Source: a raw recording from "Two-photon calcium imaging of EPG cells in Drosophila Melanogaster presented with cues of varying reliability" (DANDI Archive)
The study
The authors image EPG neurons, the head-direction (compass) cells of the Drosophila central complex, in head-fixed flies walking on an air-supported ball, to ask how cue reliability shapes the head-direction signal and how cues are combined and learned. This is one of many recordings, from several flies, and was not chosen for what it shows.

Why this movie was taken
It covers a change of closed-loop cue (moving with the fly's own turns), early in the session before any cue conflict. Adult female, 60D05/GCaMP7f; brighter means more calcium, a proxy for activity. The protocerebral bridge runs across the frame; each half maps the full circle of directions. Top: fluorescence, mean of 12 planes, so depth is lost. Bottom: rise above each pixel's 20th percentile in the clip; leftover brain movement also shows. 183 frames, 0 to 59.47 s, about 0.33 s apart, each averaging 3 volumes; motion-corrected in plane, smoothed, fixed contrast; scale not recorded. Wind alone until 19.8 s, then bright stripe alone. Ball heading: turning until about 13.5 s (net -246 degrees), nearly constant until about 48 s, then turning to -890 degrees by 58.5 s.

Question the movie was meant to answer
Where is EPG activity along the bridge over time, and does it change with the fly's turns or the cue switch?

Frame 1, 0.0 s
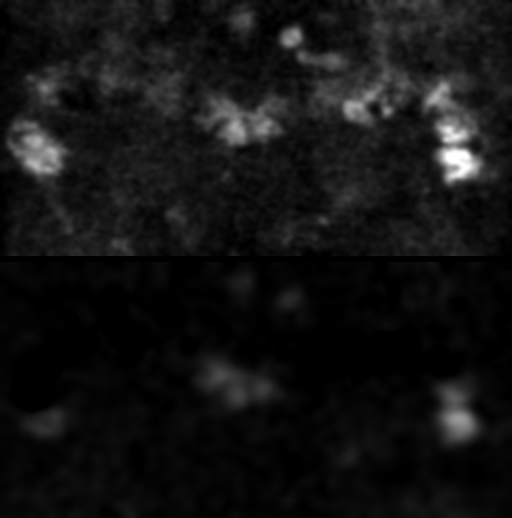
The EPG neurons are the fly's compass cells. From other work, each takes input in one wedge of the ring-shaped ellipsoid body and sends an axon to one glomerulus of the protocerebral bridge. Local excitation and broad inhibition hold activity to a single bump, which turning signals rotate around the ring and sensory cues anchor. Wedges project alternately to the two sides, so the bridge carries two copies of the bump, one per half. The recording asks whether those copies shift as the fly turns, and whether they are disturbed when wind gives way to a visual stripe.

Now, with wind as the only controlled cue, EPG calcium is raised most at the outer end of one half, moderately in the glomeruli around the midline, and weakly at the opposite outer end. These are probably not separate headings: the innermost and outermost glomeruli of each half represent neighbouring directions, so this fits one bump straddling the map's wrap-around point. The patch midway along the brighter half glows in raw fluorescence but shows almost no rise above baseline, suggesting resting signal or expression rather than current activity. Round spots above the bridge are possibly EPG cell bodies. One frame cannot show whether the bump is moving.

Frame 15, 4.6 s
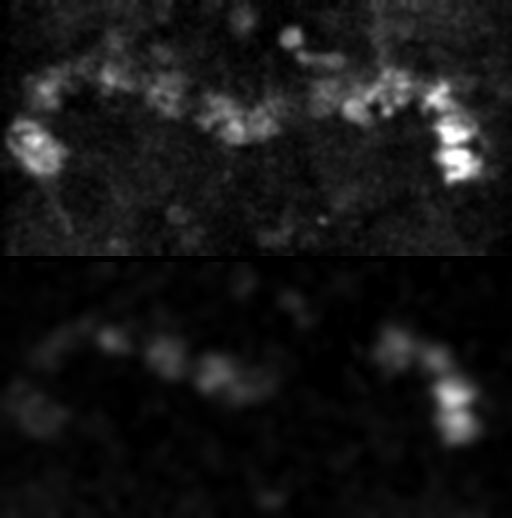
The compass bump widens more than it moves, while the fly's heading returns to where it began. In the brighter half, EPG calcium spreads inward from the outer end: the next glomeruli join weakly from 2.3 to 2.9 s, and by 4.6 s the second glomerulus is at least as bright as the outermost. In the other half, activity spreads outward from the midline into two more glomeruli, while its outer end stays weak. Both copies therefore shift the same way across the bridge, which supports the wrap-around reading, but the centre of activity has moved only about half a glomerulus (roughly 20 degrees).

Turning explains this poorly. The ball swung about 35 degrees one way by 1.5 s, swung back by 3 s, and was then nearly still, so net heading at 4.6 s is close to zero. Drift or loosening of a wind-anchored bump is possible. The starting glomeruli remain active, and slow GCaMP decay probably cannot explain several seconds of persistence, so the bump itself has likely broadened. Its strength also dips near 1.6 and 3.9 s, for reasons not shown. The resting patch still shows no clear rise, although its outer neighbour now does.

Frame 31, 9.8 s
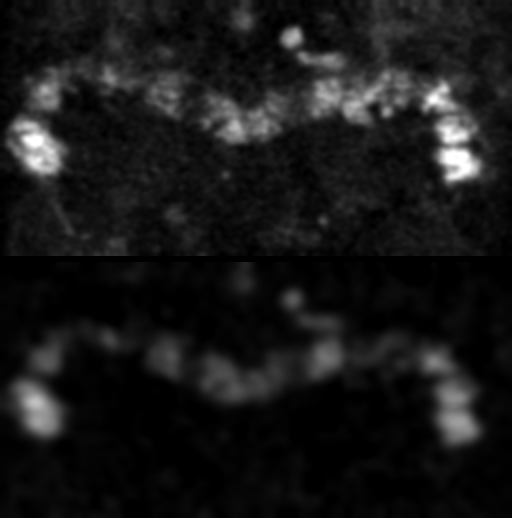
The compass bump moves back through the wrap-around point as the fly makes a sustained turn. The ball is nearly still until 6 s and then turns steadily one way, about 100 degrees by 9.8 s. Until 7.5 s EPG activity stays broad, with the two outermost glomeruli of the brighter half about equally active. The step comes abruptly at 7.5 to 7.8 s: calcium drops in the intermediate glomeruli of both halves and rises at the opposite outer end, leaving both ends and the midline. By 9.8 s the two ends are similarly active and midline activity extends into the inner glomeruli of the formerly brighter half.

Both copies again move together, by about 40 degrees, less than half of the turn. The bump therefore seems to follow the turn's direction but under-rotate, perhaps because wind anchors it imperfectly or because broad activity resists displacement. Rotation the long way round is less likely, since no peak crosses the middle of either half. A round spot and attached process above the bridge brighten too, strengthening the guess of an EPG cell body and neurite.

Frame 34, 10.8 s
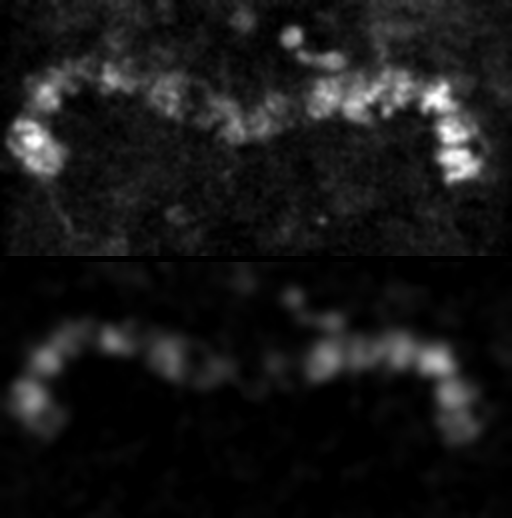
The EPG bump loses its shape and redistributes during a steady turn, about nine seconds before the cue switch, so the wind-to-stripe change cannot be the cause. At 10.1 s activity first takes a step onward, as the turn predicts: it leaves the very tip of the left half for the rest of the outer patch, and an inner glomerulus of the formerly brighter half becomes strong. Then, from 10.5 to 10.8 s, that new site weakens and calcium drains from the midline and both tips, while glomeruli nearly halfway round the ring brighten. The third glomerulus from the right outer end becomes strongest there, with its partner midway along the left half. The patch earlier read as resting signal rises a little, so its EPG axons can respond.

Total activity hardly changes, but it becomes so evenly spread that the bump's direction is poorly defined. The peak could have slipped back against the turn, hopped, or run onward around the ring too weakly or quickly to follow. The ball was turning at about 57 degrees per second, slower than an onward run of this size would need. Loss of signal within a second suggests that GCaMP decay alone did not sustain the earlier activity.

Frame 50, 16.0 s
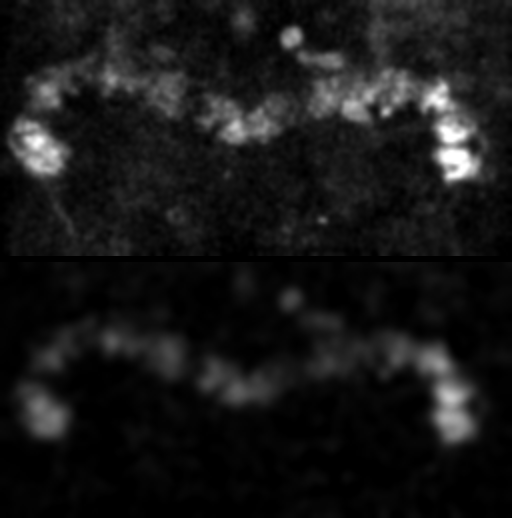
The compass bump re-forms near the wrap-around point after passing through its flattest state. At 11.4 to 11.8 s the bridge tips and midline are at their weakest so far, and the strongest pair is the third glomerulus from the right outer end and its partner midway along the left half. From 11.8 to 12.7 s the right half's strongest calcium steps outward to the second glomerulus, with the outermost recovering, and the left half refills at the midline and outer end. Both copies move together and onward, in the sense of the turn at 6 to 9.8 s, and the ball is still turning the same way.

After about 13.5 s, with heading constant, the bump shifts about half a glomerulus back by 15 s and returns by 15.7 s, strengthening meanwhile. This movement without turning suggests drift in a broad bump. The bump lies close to where it began although the ball has turned 246 degrees, which should leave it two to three glomeruli away. Either it failed to follow the turn under wind, or the poorly resolved redistribution at 10 to 12 s hid an onward lap; the movie does not separate these. Wind is still on, so none of this reflects the stripe.

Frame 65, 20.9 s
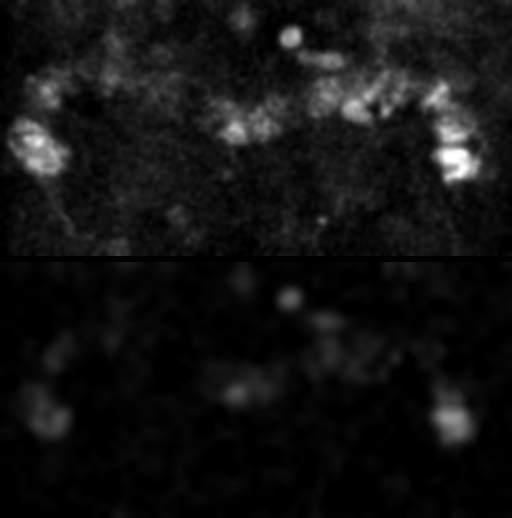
The compass bump weakens and narrows toward the wrap-around point while ball heading is nearly constant, so turning is an unlikely cause. EPG calcium first falls at the midline and outer ends, leaving a flatter profile with relatively more activity in intermediate glomeruli by 18.3 s; the midline and tips partly recover at 19.3 s. All this precedes the switch at 19.8 s. Weaker drive in a fly that has slowed or stopped is possible, but walking speed is not given.

With the stripe on, the right half's peak narrows to its outermost glomerulus by 20.9 s, while the midline stays weakly active and intermediate glomeruli in both halves fall nearly silent. The bump has thus not jumped to a new heading. The stripe may be sharpening it, but a second of data cannot separate that from the earlier decline. The presumed cell body stays bright as the bridge dims, which argues against a general focus loss and shows that its calcium does not simply track total bridge activity.

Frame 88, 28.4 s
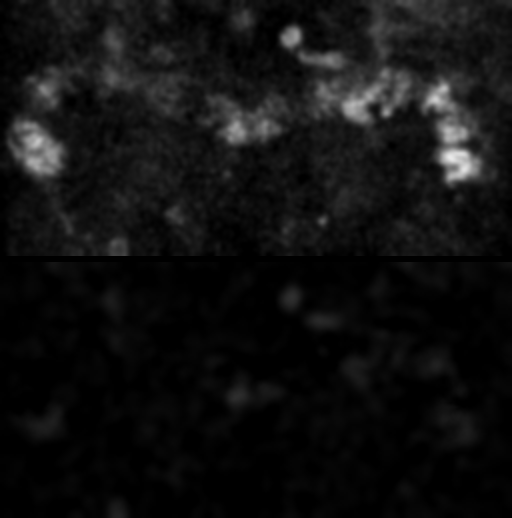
The EPG compass bump weakens but keeps its place. With the stripe on and ball heading constant, the rise above baseline shrinks along the bridge and by 28.4 s looks almost gone, lingering longest in the right half's outermost glomerulus and as a trace at the midline. Raw fluorescence tells a gentler story: the right outermost glomerulus dims only by about 15 percent from 20.9 s, the left outer end and midline by a similar amount, and these remain brighter than most intermediate glomeruli. The display measures each site against its own low level in this clip, so a long quiet stretch can hide a weak but steady bump. No new peak appears elsewhere, and the population's direction stays within about half a glomerulus, so the stripe has not visibly moved the heading estimate.

In other work, EPG bump amplitude grows with turning speed (PMC5440168), and the heading signal persists even in a fly standing still in darkness (PMC9477501). The constant ball heading fits a quieter bump that is still held, although uneven expression could also leave these glomeruli bright. The presumed cell body dims gradually, so its earlier independence may partly have been slower calcium decay.

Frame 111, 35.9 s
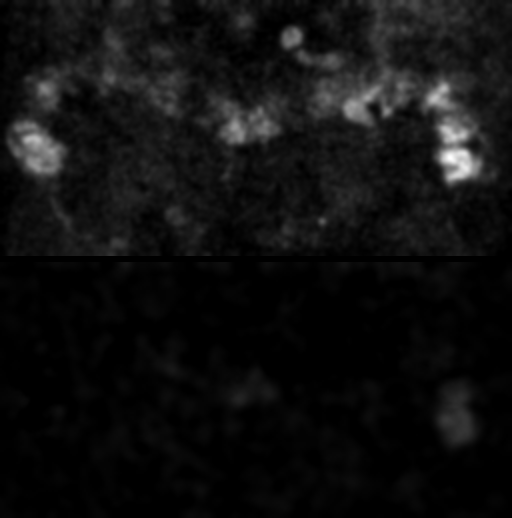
The EPG compass stays in a low-activity state and holds its bump at the same heading. In the right half, calcium in the outermost glomerulus, at times with its inner neighbour, flickers above its quiet level at 29.7 to 32.0 s, is least at 33.3 s, and rises again in both by 35.9 s. These swings are small, mostly within about 10 percent of raw fluorescence, and the outermost glomerulus stays bright throughout, so they are fluctuations in a bump that persists rather than its loss and return. The weak intermediate signal at 33.3 s is too faint and brief to count as a shift, and the population's direction stays within about half a glomerulus. The midline shows a trace at 35.9 s, a plausible partner copy.

With ball heading constant and the stripe on, a stable location is expected, but it cannot tell stripe anchoring from recurrent memory. The flicker probably reflects weak drive in a quiet fly, plus imaging noise. The presumed cell body fades slowly to baseline by about 34.6 s and does not follow the glomeruli, so it probably belongs to a neuron outside this bump, or not to an EPG neuron.

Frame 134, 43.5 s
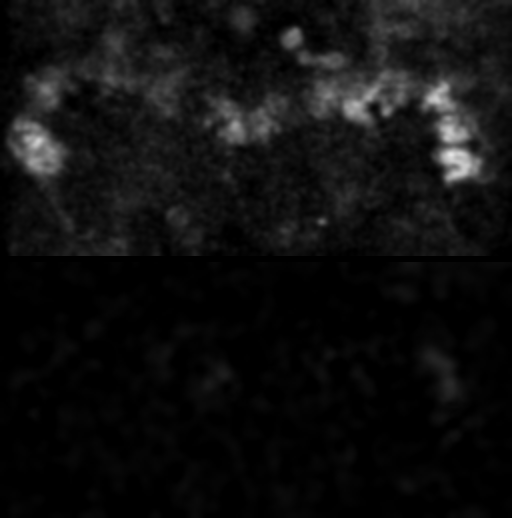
The EPG compass remains in its low-activity state, and the small rise at 35.9 s subsides. Calcium in the right half's two outermost glomeruli falls back over about three seconds to near its quiet level. The faint signals at both outer ends at 40.8 s and at the left end at 42.2 s are close to noise, and so is the pattern at 43.5 s in the right half's second and third glomeruli, which lasts a single frame and is gone in the next. It does not show a drift of the bump.

A slower change is better supported. Averaged over seconds, the balance tips slightly from the right half's second glomerulus toward the left outer end after about 40 s, by roughly a third of a glomerulus. Ball heading is constant, so this is probably slow drift or settling rather than a response to a turn.

The quiet stretch largely sets the baseline: the reference level of the outer and midline glomeruli lies within a few percent of their fluorescence now. A steady, weak bump would be subtracted away, so its absence from the rise above baseline does not show that the stored heading is lost, nor that the stripe is ineffective.

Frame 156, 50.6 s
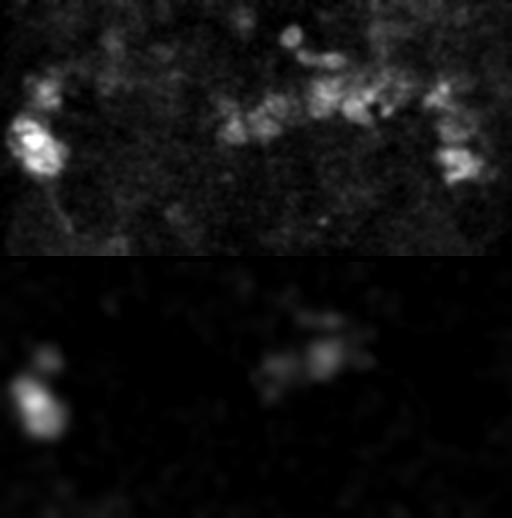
The EPG compass leaves its low-activity state and moves as soon as the fly resumes turning. Until 49.3 s the bridge shows only faint flicker. At 49.7 to 50.0 s the bump steps away: calcium rises at the left outer end and in an inner right glomerulus while it falls at the right outer end, and by 50.6 s it is strong in the left outermost patch, weaker in its neighbour, and raised in the inner glomeruli of the right half. Both copies have crossed the wrap-around point together, by about 55 to 60 degrees. This is close to the ball's turn, which averages 45 degrees per second from 49.5 s, so turning probably re-energised and rotated the bump. The stripe has been on for 30 s, so the switch is an unlikely trigger.

In raw fluorescence, the right half's second glomerulus falls about 40 percent below its quiet level and the outermost about 20 percent, and the left intermediate ones also dim. The sites that held the bump therefore were active during the quiet stretch, and are switched off as it leaves, probably helped by inhibition. The process above the bridge brightens without the round spot, weakening their presumed link.

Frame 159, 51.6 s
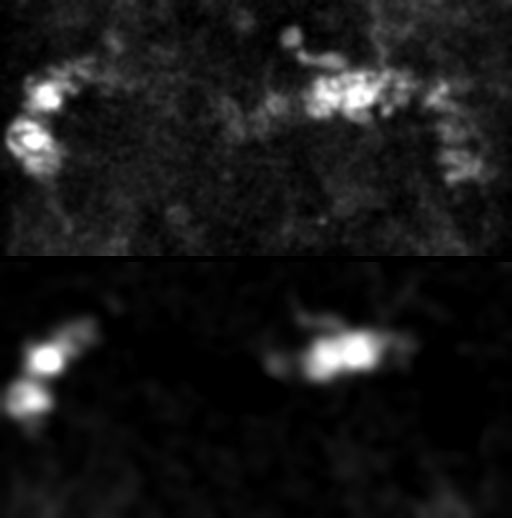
The EPG compass bump rotates onward and strengthens as the fly turns. In the left half, calcium spreads inward: the second patch overtakes the outermost by 51.6 s and the next begins to rise, while the outermost fades first at its far edge. That edge peaks about 0.3 s before the rest, so the patch probably contains two glomeruli. In the right half, activity spreads outward from the inner glomerulus to its neighbour, clear from 51.3 s, as signal near the midline weakens. Both copies move the same way, by a little over one glomerulus (roughly 55 degrees) in a second. The ball averages about 115 degrees per second after 51 s, so the bump is probably falling behind the turn.

The rise in strength probably reflects stronger self-motion drive, and the stripe turning with the fly could add to it. The right outermost glomerulus and the innermost left one have now lost nearly half their quiet fluorescence, and the right midline glomerulus about a quarter. These are the places where the bump rested, so it was present, though weaker, throughout the still period; inhibition from the moving bump may deepen the loss.

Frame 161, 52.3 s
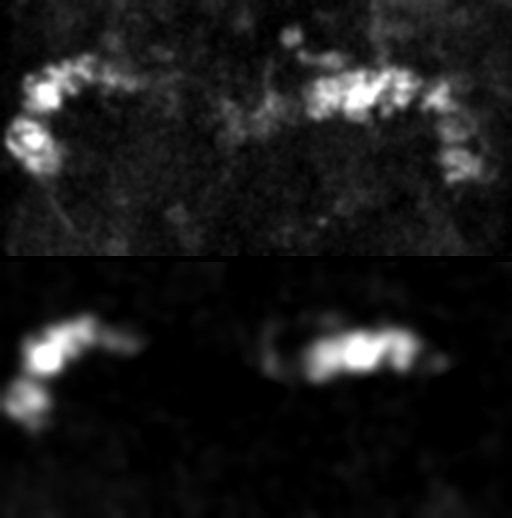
The EPG bump grows at its leading edge but its centre lags the turn. In the left half, calcium fills the third patch strongly by 52.3 s and begins to enter the fourth, while the outermost has barely faded. In the right half, the glomerulus outside the peak climbs from faint to strong, its outer neighbour begins to rise, and the end nearest the midline weakens. The brightest glomerulus in each half has not changed, and the centre of activity has advanced by less than half a glomerulus (about 15 to 20 degrees) in 0.7 s. The ball averages about 115 degrees per second here and so turns several times further.

The bump therefore widens toward the new heading before it lets go of the old one. GCaMP decay and averaging within frames may add to the trail, but real spread of activity is likely because the trailing sites barely change. Saturating turn signals or an inertial ring of recurrent excitation could both produce such a lag. The process above the bridge dims as the bump moves on, so it may belong to an EPG neuron tuned to the earlier heading.

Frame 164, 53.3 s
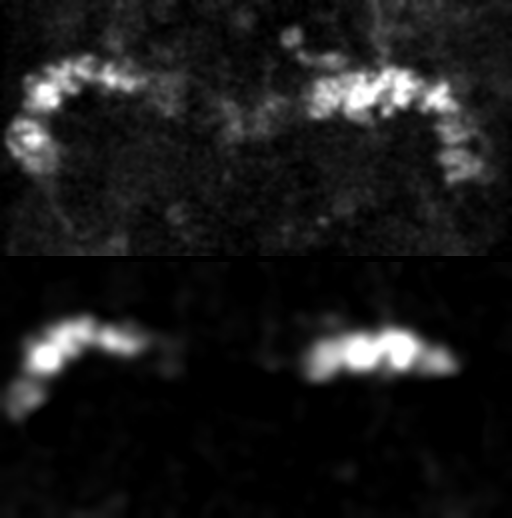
The EPG bump goes on rotating after the turn has almost stopped, as if catching up. In the right half, the glomerulus just outside the old peak brightens steadily until the two look equally strong by 53.3 s, the next one outward climbs from barely active to moderate, the innermost part of the bump dims, and the trace at the midline vanishes. In the left half, the fourth patch becomes strong and the fifth shows a first faint rise as the outermost fades. Together the copies advance by about one glomerulus (roughly 45 degrees) in a second.

The ball, in contrast, turns only about 10 degrees between 52.5 and 54 s, after its fast phase. Calcium kinetics could delay the reading by a fraction of a second, but this shift is probably also a real delay of the compass, or correction toward the stripe's new position. The left peak still appears to sit in the second patch. This need not mean that the copies disagree: that patch is also bright at rest, so higher expression could exaggerate its signal.

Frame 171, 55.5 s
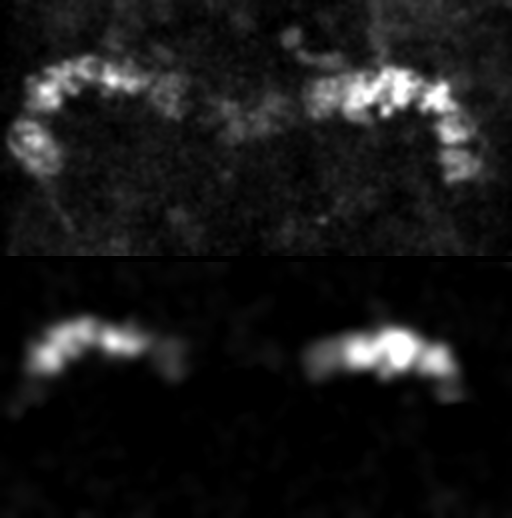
The EPG bump pauses and then rotates slowly onward, following the ball's own pause and slow turn, while its trailing side clears decisively. From 53.3 to 53.9 s the bump hardly moves, as the ball stays almost still. It then advances about half a glomerulus by 55.2 s: the innermost active glomerulus in the right half fades steadily and the old peak weakens, leaving its outer neighbour the clear maximum by 55.5 s. The third glomerulus from the outer end stays strong, and the second rises clearly only at 55.5 s. That second glomerulus had dimmed below its quiet level earlier, so inhibition there is probably giving way to excitation as the bump arrives.

In the left half, the outermost patch falls almost silent by 54.9 s, the second loses its dominance to the fourth, and the fifth climbs slowly. This supports the view that the two copies agree and that the left peak lagged only in appearance.

The ball turns nearly 60 degrees between 54 and 55.5 s, against roughly 25 degrees for the bump. Slow turning thus explains the slow rotation, with some under-rotation or lag left over.

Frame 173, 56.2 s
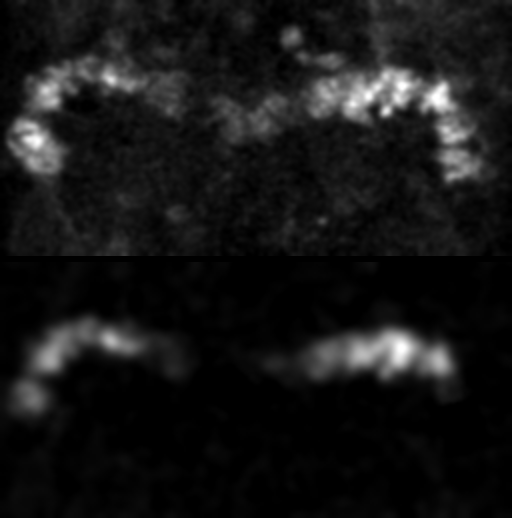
The EPG bump weakens sharply and activity begins to reappear on its trailing side, interrupting the slow rotation seen through 55.5 s. In the left half, the nearly silent outermost patch regains calcium within one frame, by 55.9 s, and holds it, while the second to fifth dim. In the right half, the main peak stays in place but fades, the glomeruli toward the midline hold or gain a little, and the second from the outer end loses some of its new rise. The bump's overall strength falls to about a third in 0.7 s, while its apparent centre slips back by roughly half a glomerulus or a little more.

The ball shows no sign of turning back: it moves about 80 degrees further in the same direction between 55.5 and 57 s, although a brief counter-turn between its samples cannot be excluded. Drift, a correction by the stripe, or a hop in which one site fades as another is recruited fits better than a simple reversal of self-motion. Fast rotation onward has little support so far, because the next left glomeruli fade rather than fill. Old peaks persist partly through GCaMP decay, so the true change may be larger than it looks.

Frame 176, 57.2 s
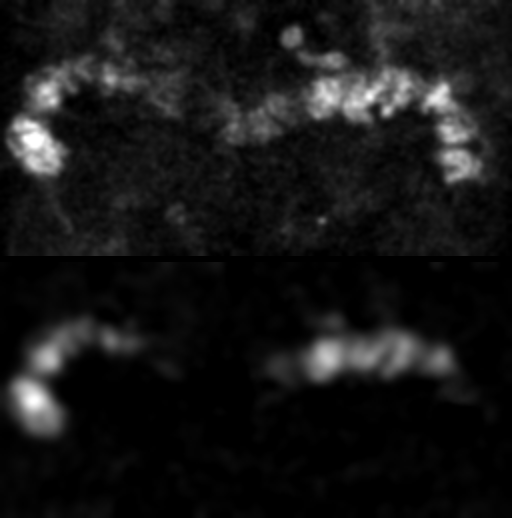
The EPG bump re-forms near its position of about 51 s, mainly by fading at one site and growing at another. In the left half, calcium climbs steadily in the outermost patch and spreads to its far edge, the part that faded first at 51.6 s; it leads the second by 56.9 s, while the third to fifth fade. In the right half, the innermost active glomerulus becomes brightest as the former peak declines, and a weak signal strengthens toward the midline. The centre has shifted back by about two and a half glomeruli since 55.5 s, yet the glomeruli between the old and new sites never take a turn as the peak. This looks more like a hop than smooth reverse rotation.

The fly's turn does not explain the direction, since the ball keeps moving onward, about 80 degrees between 55.5 and 57 s. Correction by the stripe or drift across a weakened bump is possible. A full onward lap hidden by frame averaging would need far more rotation than the ball made, and the left glomeruli on that route stay low. The process above the bridge brightens again, as at 50.6 s, strengthening the guess that it belongs to an EPG neuron tuned near this heading.

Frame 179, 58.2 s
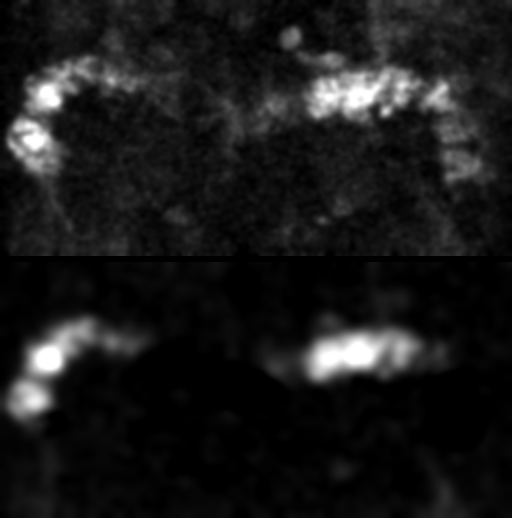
The EPG bump strengthens, narrows and rotates onward as the fly enters its fastest turn. Until 57.5 s the old leading side is still emptying, with the right half's third glomerulus from the outer end fading. Then, from 57.8 s, the left second patch brightens and overtakes the outermost by 58.2 s, as calcium drains from the left tip. In the right half, the peak steps outward by one glomerulus and its outer neighbour recovers. Both copies move together, by nearly one glomerulus in the last 0.7 s, and the bump's strength doubles over the second.

Fresh growth on the leading side points to renewed self-motion or stripe drive: the ball turns about 250 degrees between 57 and 58.5 s, averaging 165 degrees per second. The bump's own pace, around 60 degrees per second, lags well behind, as in the previous fast turn at 51.6 to 52.3 s. The right outer glomeruli and midline lose raw fluorescence meanwhile, consistent with broad inhibition sharpening a strong bump.

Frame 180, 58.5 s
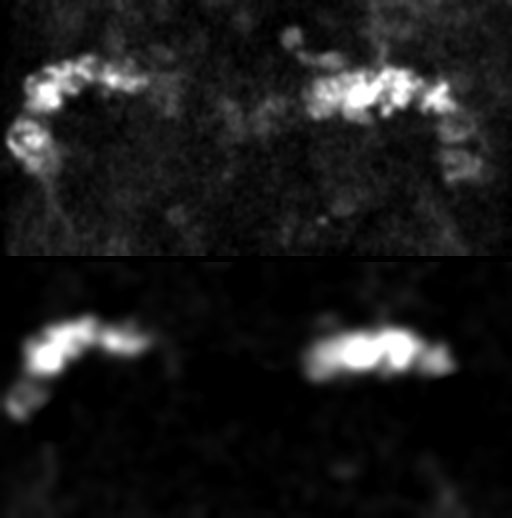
The EPG bump rotates onward in its original direction, faster than in any earlier stretch of clear onward rotation. In the left half, calcium in the outermost patch falls by more than half in a single frame, while the third and fourth brighten strongly and a faint rise reaches the fifth. In the right half, the innermost active glomerulus fades and the trace toward the midline disappears, while the old peak's outer neighbour becomes about equally bright and the third from the outer end switches on.

The bump's centre has moved nearly one glomerulus in 0.33 s, about 120 degrees per second, during a turn that averages 165 degrees per second. A similar rearrangement took seconds from 51.6 s, so the compass speed varies. The rapid loss also shows that GCaMP can clear quickly here.

The bump now sits where it was at 53.3 s, and the ball has since turned about 390 degrees, one lap plus 30. The compass thus agrees with heading again to within about one glomerulus, even though no full lap of the bump was seen. Anchoring to the stripe could restore such agreement after a hop. The two outermost right glomeruli still show no rise, consistent with continued inhibition ahead of the bump.

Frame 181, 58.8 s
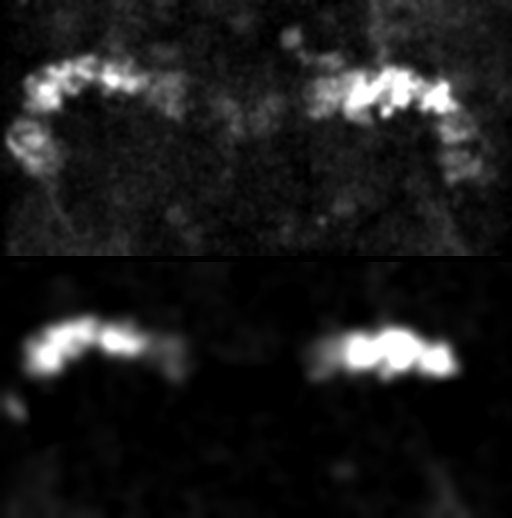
The EPG bump keeps rotating in the same direction at a similarly fast pace, with the leading side filling as the trailing side empties. In the right half, calcium in the third glomerulus from the outer end climbs from moderate to near the peak's strength within one frame, its inner neighbour becomes the likely maximum, and the innermost active glomerulus loses more than half its rise. In the left half, the fourth glomerulus strengthens, the fifth goes from a trace to a clear rise, and the outermost keeps only a remnant at its far edge. Both copies have again moved about half a glomerulus or a little more in 0.33 s.

The listed turn runs to 58.5 s, so this step may be its last part, with calcium lagging behind spiking, or the fly may still be turning. The process above the bridge dims again as the bump leaves, as at 52.3 s, which supports its tuning to the earlier heading.

